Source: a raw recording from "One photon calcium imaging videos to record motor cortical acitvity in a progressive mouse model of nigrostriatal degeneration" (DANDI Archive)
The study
MitoPark mice, which gradually lose nigrostriatal dopamine neurons, and control mice were imaged repeatedly at several ages during a reach-to-grasp task, to ask how primary motor cortex (M1) activity and skilled movement relate to declining striatal dopamine.

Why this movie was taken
It is one of many recordings in that collection, not chosen for its content. It shows control mouse ncb2746 at the 16-week age point, freely moving; reach times are not given. AAV-CaMKII-GCaMP6f was injected in M1 opposite the dominant paw; the cells are listed as layer 5 corticospinal neurons. A prism lens and head-mounted one-photon microscope view M1 from the side. GCaMP6f brightens as calcium rises when a neuron fires. Left: fluorescence with out-of-focus glow; any vessels look dark. Right: dF/F minus its 25 px blur, removing field-wide changes, zeroed at each pixel's 25th percentile, from -0.6% (black) to +7.6% (white); vessel edges can also show with motion or width changes. Recorded at 20 Hz, 7 raw frames averaged per movie frame (0.35 s), so brief events are blurred. The clip covers 0 to 59.45 s, an excerpt (raw frames 16225-17421 of 26782). No motion or bleaching correction was applied here; scale unknown; the view may be rotated or mirrored.

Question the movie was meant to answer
Which neurons in the M1 field change in calcium during the session, when, and with what spatial pattern?

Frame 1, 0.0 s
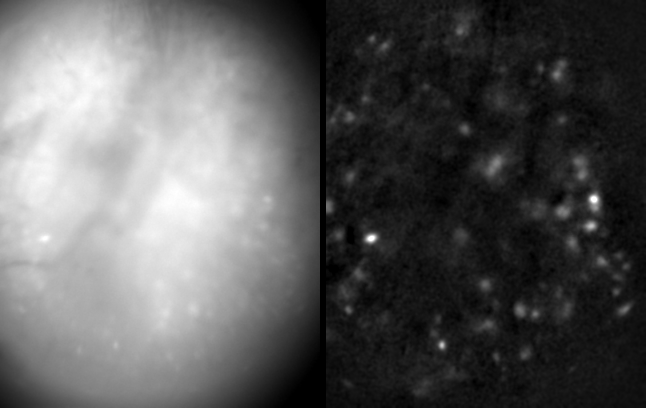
The population on view is pyramidal neurons of primary motor cortex, listed as layer 5 corticospinal cells, whose axons carry motor commands to the spinal cord. In other work, inputs from thalamus, other cortical areas and local neighbours drive these cells to fire in different combinations around a reach. Each spike burst opens voltage-gated calcium channels; GCaMP6f binds the calcium and brightens within tens to hundreds of milliseconds, then fades over a second to a few seconds, depending on the size of the burst and how fast the cell clears calcium. This control mouse has its nigrostriatal dopamine neurons, so the recording gives a reference for M1 activity when striatal dopamine is intact.

At the start, the network is already active, but sparsely and unevenly. A few dozen compact, soma-like spots stand above their own quiet level in dF/F, and only a few are strong, including an isolated cell near one edge of the field and a pair within a loose cluster on the opposite side. Those cells have probably just fired bursts, while the dimmer ones are firing less, decaying or out of focus. Broader, hazy patches probably come from deeper cells or neuropil. Dark bands in raw fluorescence are probably vessels absorbing light. One frame cannot show whether activity is rising or falling, or whether the mouse is reaching.

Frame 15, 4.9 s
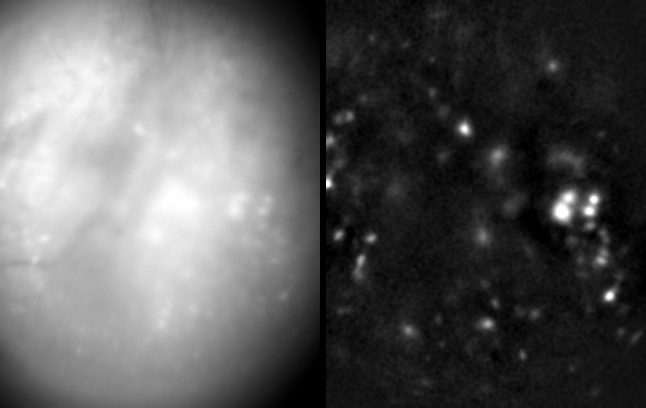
The active set turns over within seconds, as different neurons fire in turn rather than the whole field rising together. In the loose cluster, one cell already bright at the start climbs until 1.4 s, so it is firing through that time, then dims smoothly and halves in about two seconds. It is still bright at 3.1 s, but calcium clearance after the burst explains that without further firing. A curved band beside it brightens with it and fades over about two seconds; it could be a dendrite, overlapping cells or a vessel edge.

As that cell dims, a tight group of about four neighbours rises between 4.2 and 4.9 s, peaking together and bright enough to show in raw fluorescence. Shared input or local excitatory connections could recruit them together, but the movie cannot separate these. The dark rim around them probably comes from blur subtraction, so it is not evidence of inhibition.

Elsewhere, the isolated edge cell declines, a pair on its side flares near 2.4–3.1 s and fades, and a solitary cell far from the cluster is bright from 4.2 s. Another distant neuron climbs for nearly three seconds to a peak near 3 s, a slow rise that points to repeated firing, and then decays. Any link to reaching remains unknown.

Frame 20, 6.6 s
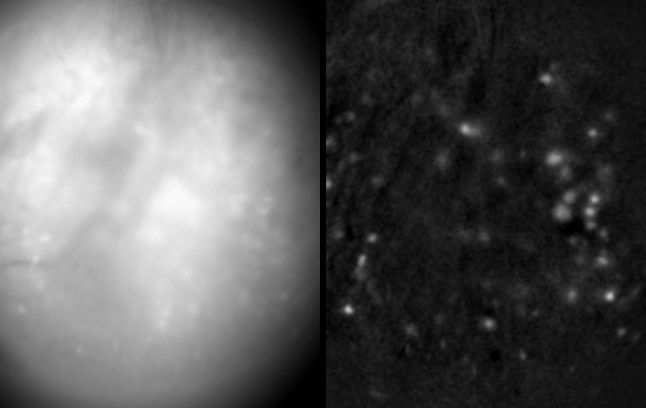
The tight group of neighbours has mostly stopped bursting, and its calcium is being cleared. All four cells dim from 4.9 s with no renewed rise, quickly at first and then more slowly, though they remain above their quiet level at 6.6 s. This smooth shared decline fits calcium extrusion and GCaMP6f unbinding after a burst, perhaps with some residual firing. Their overlapping decay again suggests common input but does not prove coupling.

As they fade, a neighbouring site takes over. A curved band beside the group brightens by 5.2 s, then one end becomes a compact, soma-like spot at 5.6–5.9 s while the rest dims. That favours overlapping cells with different timing over a vessel edge.

Recruitment also continues far away: a cell near the opposite edge rises from 5.6 s, and another beyond the cluster appears at 6.6 s. The solitary cell decays slowly as a weaker source beside it emerges. Faint streaks at 6.6 s probably reflect slight tissue motion, not firing.

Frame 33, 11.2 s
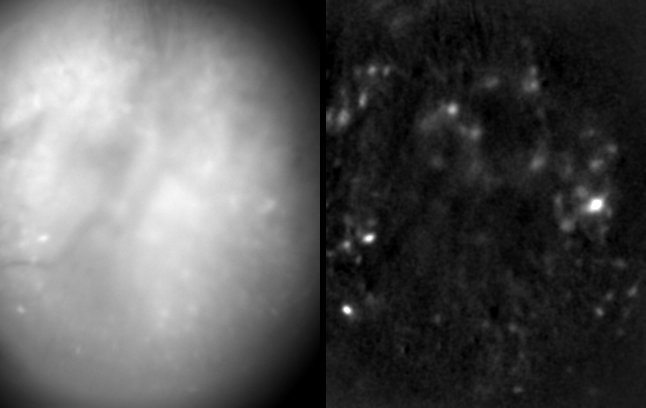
The network shifts from staggered firing within the cluster to two cells active on the opposite side, then to a new, wider set of neurons. By 7.3 s, several cluster cells and others beyond it rise together, and most are dimmer within a second or two. An arc of neighbours fires in order along its length: one end peaks near 7.5 s, the middle at 8.4 s and the far end near 9.1 s, and all have dimmed by 10.5 s. This stepwise recruitment fits local excitation or staggered input, with nearby cells joining different, partly overlapping activity groups.

The isolated edge cell strengthens from 8.0 s, and another on its side climbs steadily from about 6 s. They peak at 9.4 and 9.8 s, then decline, although both are still bright at 11.2 s. The second cell's rise of nearly four seconds indicates repeated firing up to its peak; after that, slow calcium clearance is enough to keep both cells bright.

Between 10.5 and 11.2 s, one cluster site flares intensely, visible even in raw fluorescence, probably from a strong burst; overlapping cells remain possible. Scattered somata far away brighten in the same interval, which could reflect shared drive or chance overlap. Streaks nearby suggest motion contributes to some weaker signals, and no behaviour is identified.

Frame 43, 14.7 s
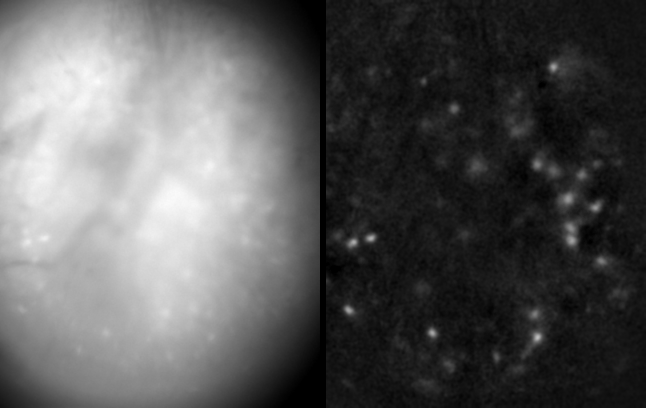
Activity moves from one dominant cell to a chain of less intense neighbours, as early bursters clear calcium while others start firing. The intense cluster site peaks at 11.2–11.5 s, is already falling by 11.9 s and halves over about two seconds without a rebound, as expected once strong firing stops. A teardrop-shaped neighbour outside the cluster rises by 11.9 s, peaks near 12.6 s and fades; its tapering end may be a proximal dendrite, though an overlapping cell could look similar.

Within the cluster, the site at the far end of the earlier arc, which peaked near 9.1 s, brightens again at 11.9 s, weakens by 12.9 s and flares more strongly at 13.6–14.0 s, so one cell probably bursts repeatedly or overlapping cells fire in turn. By 14.7 s several somata are active between the teardrop cell and the cluster's far side, suggesting shared drive to a local group.

Across the field, the isolated edge cell dims and scattered cells beyond the pair fade. Several distant cells brighten by 14.7 s, so decay in one set overlaps recruitment of another.

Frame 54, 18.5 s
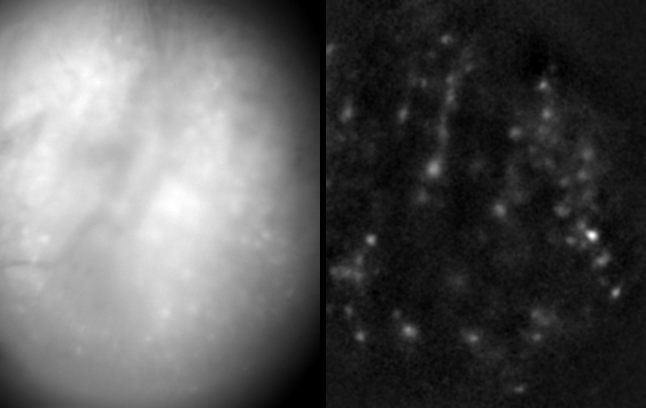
The local chain finishes a shared burst, the field falls almost quiet, and activity then passes to more distant cells, including one whose dendrite seems to light up. The chain's somata brighten together to a peak near 15.4 s, supporting shared drive, then mostly decline through 17.8 s as calcium is cleared. A tapered cell beside them climbs until about 16.4 s, a second after the chain peaks, so it probably fires for longer. Raw fluorescence also rises by about 3% across the whole field to 16.1 s, as streaks appear; tissue movement or widespread neuropil activity could cause this glow, which blur subtraction hides. By 18.5 s a single site on the cluster's far side flares, while many neighbours are only weakly active.

Away from the cluster, a thin process appears by 17.8 s and brightens by 18.5 s, ending in a compact soma that brightens with it. This fits an apical dendrite, the long process a layer 5 neuron sends toward the cortical surface, with calcium entering during back-propagating or dendritic spikes. One bead along it peaks near 17.9 s, before the soma, so that bead is probably a different cell; a vessel edge or motion could also contribute.

Across the field, one member of the edge pair fades while the other stays active.

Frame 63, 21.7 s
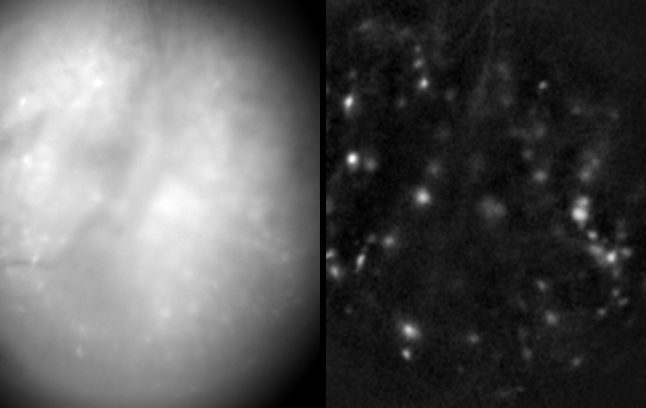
Activity passes to new cells both within the cluster and across the field, while the putative dendrite's signal clears. The thin process fades sharply between 18.9 and 19.6 s, and its soma dims more gradually. That suits a dendrite, whose high surface-to-volume ratio speeds calcium removal, although one bead lingers past 20.3 s and may be a separate cell. A neighbour just beyond the soma rises from 20.6 s and is bright by 21.7 s.

In the cluster, the far-side site stays strong through 19.6 s, so it probably kept firing, then declines. Two touching somata beside it brighten together from 20.3 s, peak near 21.0 s and begin to fade as cells farther along the chain rise by 21.7 s. This overlapping order could reflect local excitation or staggered shared input.

Across the field, one cell turns on by 20.3 s and another is strong by 21.7 s. An elongated signal there lies beside a dark, vessel-like line, so vessel motion may contribute.

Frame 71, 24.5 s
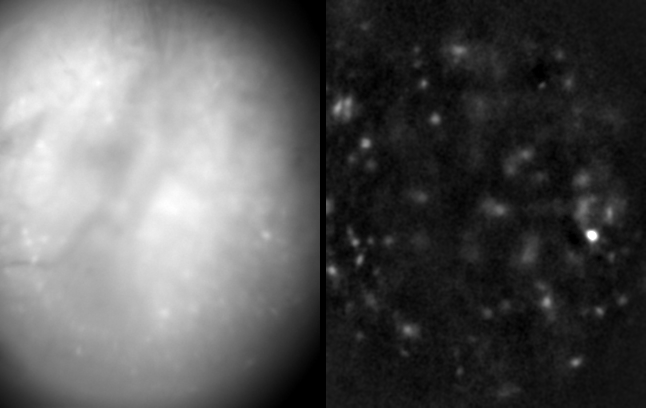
The network hands off again, ending with one cluster neuron in a very strong burst while most earlier bursters clear their calcium. The two touching somata dim by 22.7 s without rebounding, leaving a loose ring of weakly active neighbours. One site in that ring is the far-side cell that burst at 18.5–19.6 s; it has decayed to about a third of that peak by 23.4 s, jumps by 24.1 s and is still climbing at 24.5 s, bright enough to show in raw fluorescence. The same site is therefore recruited again within about five seconds, and more strongly. Its steep rise suggests rapid, high-frequency firing; its neighbours do not match it, so any shared drive reaches them unequally.

Before this, a compact cell rises within the hazy central patch by 22.7 s and fades after 23.4 s. A solitary cell and an adjoining pair of sites nearer the cluster both peak around 23.4 s, the pair fading more slowly. This overlap suggests distributed input, though a chance coincidence is possible.

Across the field, the strong cell decays as another site nearby brightens by 24.1 s. The edge signal splits into stripes by 24.5 s, so motion or a vessel edge may contribute there.

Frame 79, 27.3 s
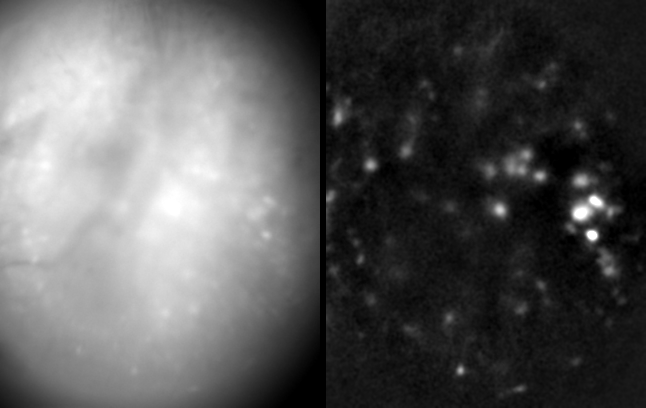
The network goes from one dominant cell to a coordinated burst, the strongest shared recruitment so far. The intense cluster neuron dims from 24.8 to 26.2 s as calcium clears, then rebrightens by 26.9 s, so it probably fires a second burst. As it does, two ring neighbours that were only hazy at 26.2 s jump to near its intensity by 27.3 s, and all three show in raw fluorescence.

Midway between the cluster and the field centre, recruitment is more gradual: one soma turns on at 24.8 s, a second by 25.9 s and several more by 26.9 s. A compact cell also sharpens within the hazy central patch. Such near-simultaneous rises across separated groups favour a common input, though local excitation may amplify it. The dark gaps around them probably come from blur subtraction.

Farther across, a soma with a thin, dendrite-like process brightens by 26.2 s, then fades. Many other cells weaken, so this is not a field-wide rise.

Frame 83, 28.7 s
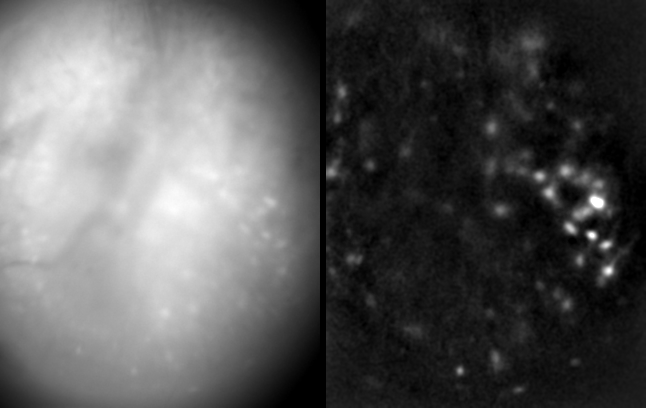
The coordinated burst breaks up and then widens, as a second wave of neurons fires while most of the first clears its calcium. Of the three dominant cluster cells, the largest fades steadily and the lower one dims more slowly, but the third rebrightens by 28.3–28.7 s, so it probably fires again. A soma at the far end of the chain brightens by 27.6–28.0 s, and a thin process leading away from it appears by 28.0 s. This is probably a dendrite, though a vessel edge could look similar.

From 28.3 s, several cells appear around the previously dark gap between the cluster and the midway group, and by 28.7 s others join along the chain. That nearly joint onset favours shared drive to a local population, perhaps amplified by recurrent excitation. Most midway cells meanwhile decay, although one peaks near 28.0 s and a separate soma beyond them rises by 28.3 s. Several cells across the field also dim, so recruitment remains spatially selective.

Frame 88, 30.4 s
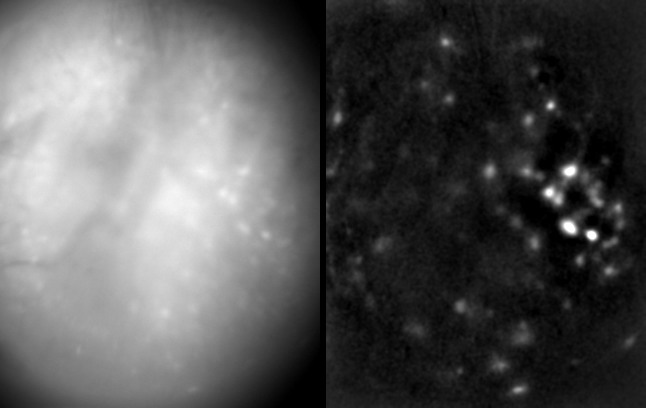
The second wave turns from a brief burst into sustained firing in a few local neurons, while its former leader goes quiet. The cell that dominated the ring around the dark gap dims steadily from 28.7 to 30.4 s, as expected when calcium is cleared without much renewed firing. Two other ring somata and a larger one beside them strengthen instead, and all show in raw fluorescence. One of the two peaks near 29.7 s and is dimming by 30.4 s, whereas the other and the larger soma keep climbing, so they probably keep firing. Next to the larger soma, the neuron that burst near 24.8 and 27.3 s dims until 29.7 s and then rebrightens, suggesting a third burst. Shared drive may start these cells together, but their different durations point to unequal input or excitability.

The putative dendrite at the chain's far end fades faster than its soma, consistent with their belonging to one cell.

Toward the field centre, one soma peaks near 29.7 s, then weakens, while two others nearby turn on in sequence. Beyond the ring, one cell climbs from 29.0 s and another appears by 30.4 s. Scattered distant cells also brighten, so recruitment extends past the cluster.

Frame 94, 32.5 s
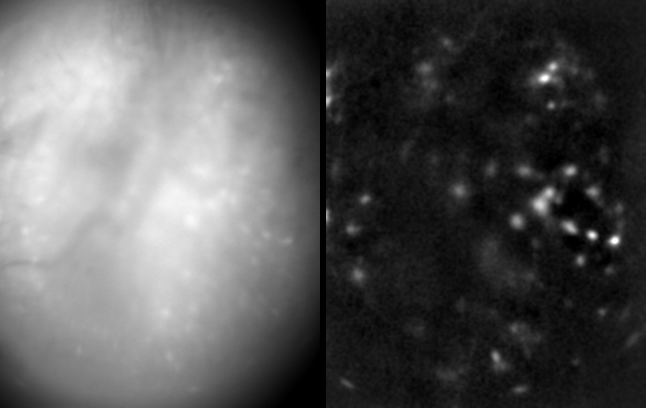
The sustained local firing winds down, and activity passes to fresh neurons around the ring and to a separate group beyond it. The three strongest ring somata hold until about 30.8 s, then dim smoothly without rebounding, so firing has probably slowed enough for calcium clearance to dominate. They are still above their quiet level at 32.5 s, perhaps because some spikes continue.

Their neighbours turn on in sequence. A soma at the ring's outer edge climbs from 30.8 s and becomes one of its brightest cells, one toward the field centre jumps between 31.5 and 31.8 s, and a site touching the ring's inner side swells by 32.2–32.5 s. These staggered onsets suit unequal or delayed shared input, or local excitation, better than one synchronous drive.

Beyond the ring, a tight group emerges at 31.8 s and is strong by 32.5 s, while a nearby pair fades. Across the field, several somata also brighten, though signals at the extreme edge could include motion.

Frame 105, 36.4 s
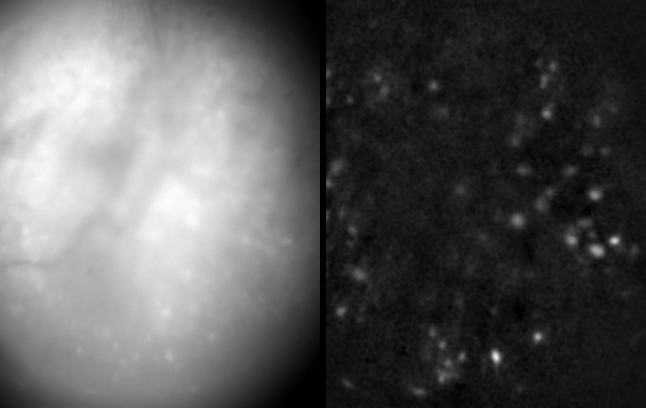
The local burst around the ring ends and activity thins out, then earlier cells and new distant ones are recruited. Most ring somata fade smoothly from 32.5 to 35.0 s, and the tight group beyond them dims by 33.9 s, so calcium clearance outpaces any remaining firing. The outer-edge soma is slower: it peaks near 32.9 s and has lost only about 40% of its signal by 36.4 s, when other ring cells halve in roughly two to three seconds. It may keep spiking a little or simply clear calcium more slowly; its smooth decline cannot separate these.

Some cells then rejoin. A soma on the field-centre side dims to 33.9 s and rebrightens by 35.3–35.7 s; another on the ring's outer side recovers by 36.4 s as two sites near the outer-edge soma emerge. Renewed input to a partly overlapping set is likely. Between ring and tight group, one soma peaks near 35.0–35.3 s, with a hazy patch beside it, perhaps a deeper cell or neuropil.

Far from the ring, one cell turns on by 33.9 s and decays slowly. By 36.4 s a previously faded cell there flares with a faint, dendrite-like tail, as several small somata nearby become active.

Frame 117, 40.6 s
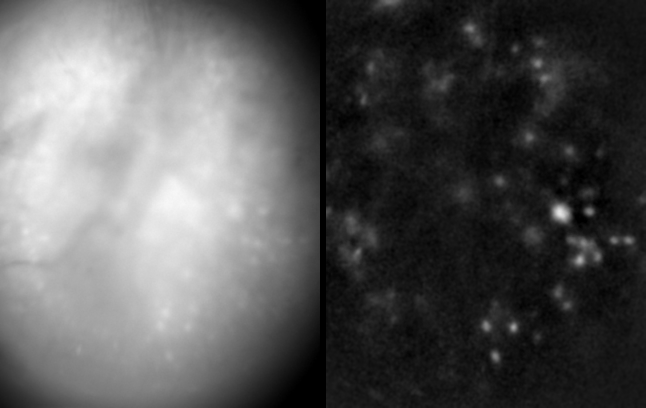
The network concentrates its firing in one spot on the ring's field-centre side, then spreads again. Two touching sites there rise by 37.1 s and merge into an intense signal by 37.8 s, visible in raw fluorescence; one peaks at 37.4 s and fades quickly as the other takes over. These two sites also flared together at 4.9 s and near 15 s, so they may share an input. The second dims to 39.5 s and rebrightens by 40.6 s, this time without the first, so it probably fires again alone. A neighbour toward the ring's outer side peaks about a second later, near 38.9 s, suggesting delayed shared input or local excitation. Raw fluorescence also rises by about 3% across the whole field at 37.4 s, perhaps from tissue movement or widespread neuropil activity.

A pair of touching somata just beside them fades slowly to 39.9 s, before a tight group lights up there by 40.6 s. Beyond the ring, one soma climbs to a peak at 38.8 s and then decays, while another pair turns on at 39.2 s and weakens by 40.6 s. The cell with the dendrite-like tail dims and then recovers by 39.2 s, suggesting a second burst, as the small somata beside it go quiet.

Hazy patches across the field and at its edge strengthen late, perhaps deeper cells, neuropil or motion.

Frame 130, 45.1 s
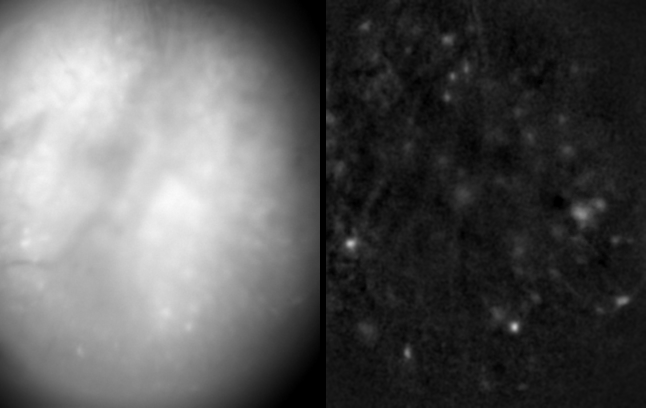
Firing passes from the ring to a single neuron beyond it, while the rest of the population thins out before a new local burst. The intense site on the ring's field-centre side dims steadily from 40.6 to 43.7 s, and the tight group beside it fades too, so calcium clearance outpaces firing. Beyond the ring, the soma that peaked at 38.8 s and had fallen by half climbs again from 41.3 s to a larger peak at 42.7 s. A rise lasting over a second suggests repeated spikes; afterwards it halves in about 2.4 s, so its brightness at 45.1 s needs only slow clearance. Its two companions fade early, suggesting that input or excitability differs between neighbours.

Near the field centre, a soma and a straight, thin process brighten together by 42.0 s. By 42.7 s the process has lost most of its signal while the soma keeps about 70%. Faster loss in the thinner compartment fits a dendrite, but the vessel-like band nearby makes vessel motion possible.

By 45.1 s, touching sites inside the ring jump within 0.7 s, probably recruited by shared input. Across the field, a compact edge cell sharpens from 44.4 s. Streaks at 45.1 s suggest motion, so elongated flares then are less certain.

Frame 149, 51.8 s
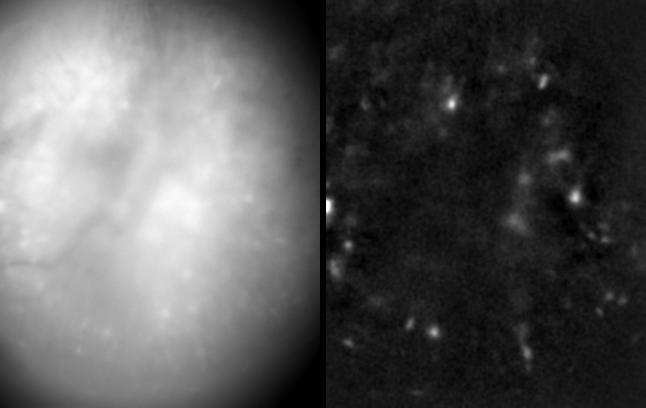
The network ignites in a brief burst, quiets, and then recruits other neurons. The sites inside the ring intensify with a touching neighbour, which becomes one of the brightest cells; both peak at 45.8 s. These two neurons also jumped together near 27 s, so they probably share an input or excite each other. Somata toward the field centre and well beyond it rise by 46.2 s as well, but scattered cells start at many other times too, so this wider coincidence could be chance. Most are dimmer by 47.2 s as calcium clears.

Firing then passes to other cells. At 47.9 s the ring neuron that burst repeatedly between 24 and 31 s fires again, and by 48.3 s one nearer the field centre and a tight group beyond the ring are bright; by 49.7 s most have faded, the tight group more slowly.

One distant soma peaks near 46.2 s and decays slowly; at 50.7 s a separate soma touching it flares, so two neighbours fire several seconds apart. Another distant cell begins a slow climb near 48.5 s. Hazy sites midway also rise at 50.7 s, perhaps deeper cells or neuropil. By 51.8 s a ring site beside the earlier burst and a distant soma fire strongly. A beaded, tapering signal elsewhere could be a dendrite or overlapping cells; an edge spot may partly reflect motion.

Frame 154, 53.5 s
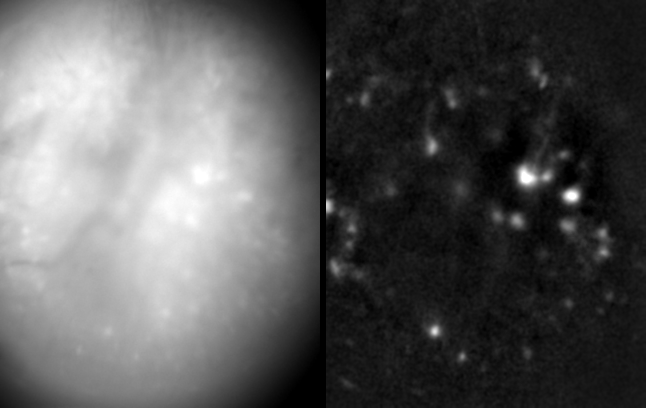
The network builds a new local burst over about a second, and two cells seem to show their dendrites as they fire. Around the ring, one outer site fades after 52.5 s as others rise: two touching sites on the field-centre side appear by 52.8 s, and one becomes intense by 53.5 s, visible in raw fluorescence. Its bent outline suggests two overlapping somata. The already active ring site also strengthens, with a slight shift that could mean an overlapping neighbour joins it. A hazy patch nearby resolves into two somata, and a group beyond the ring follows. These staggered rises suit shared input with local amplification.

Away from the ring, a soma and thin process brighten together from 52.8 s. By 53.5 s a fainter process leads from beside the most intense ring site in a similar direction, close to that of the processes seen near 18 and 42 s. Such alignment fits apical dendrites heading toward the cortical surface, perhaps carrying back-propagating spikes, though vessel edges or motion remain possible.

The earlier solitary cell and beaded signal fade, while one distant soma, climbing since about 48.5 s, continues to strengthen, so it is probably firing repeatedly.

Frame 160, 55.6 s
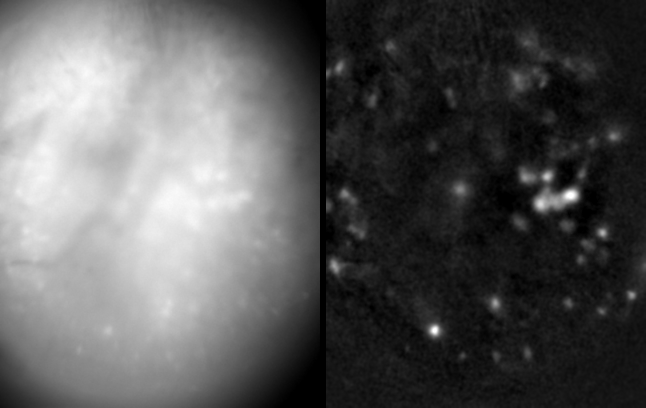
The local burst moves across the ring, from the intense site to cells in the formerly dark gap, while calcium clears from the first cells and their processes. The intense site peaks near 53.5 s and then dims steadily. Its process is clearest at 53.5–53.9 s and hard to follow by 54.9 s, too faint to time well. The isolated soma-process pair is clearer: the process is gone by 54.9 s while its soma keeps about half its signal. This faster loss strengthens the dendrite reading.

A soma inside the ring appears at 54.2 s and is strong by 54.6–54.9 s. A site between it and the long-active ring soma then fills in, and that soma rebrightens by 55.6 s, probably with another burst. This stepwise recruitment suits local excitation or staggered shared input. A thin process beside it lights up too, perhaps its dendrite, though it runs toward another newly active cell.

Beyond the ring, one soma peaks near 54.2–54.6 s as neighbours join. The distant soma reaches its peak at 55.6 s after a climb of about seven seconds, far longer than one burst, so it has probably been firing throughout. A second distant soma rises from 54.6 s, and the hazy central patch rises slowly.

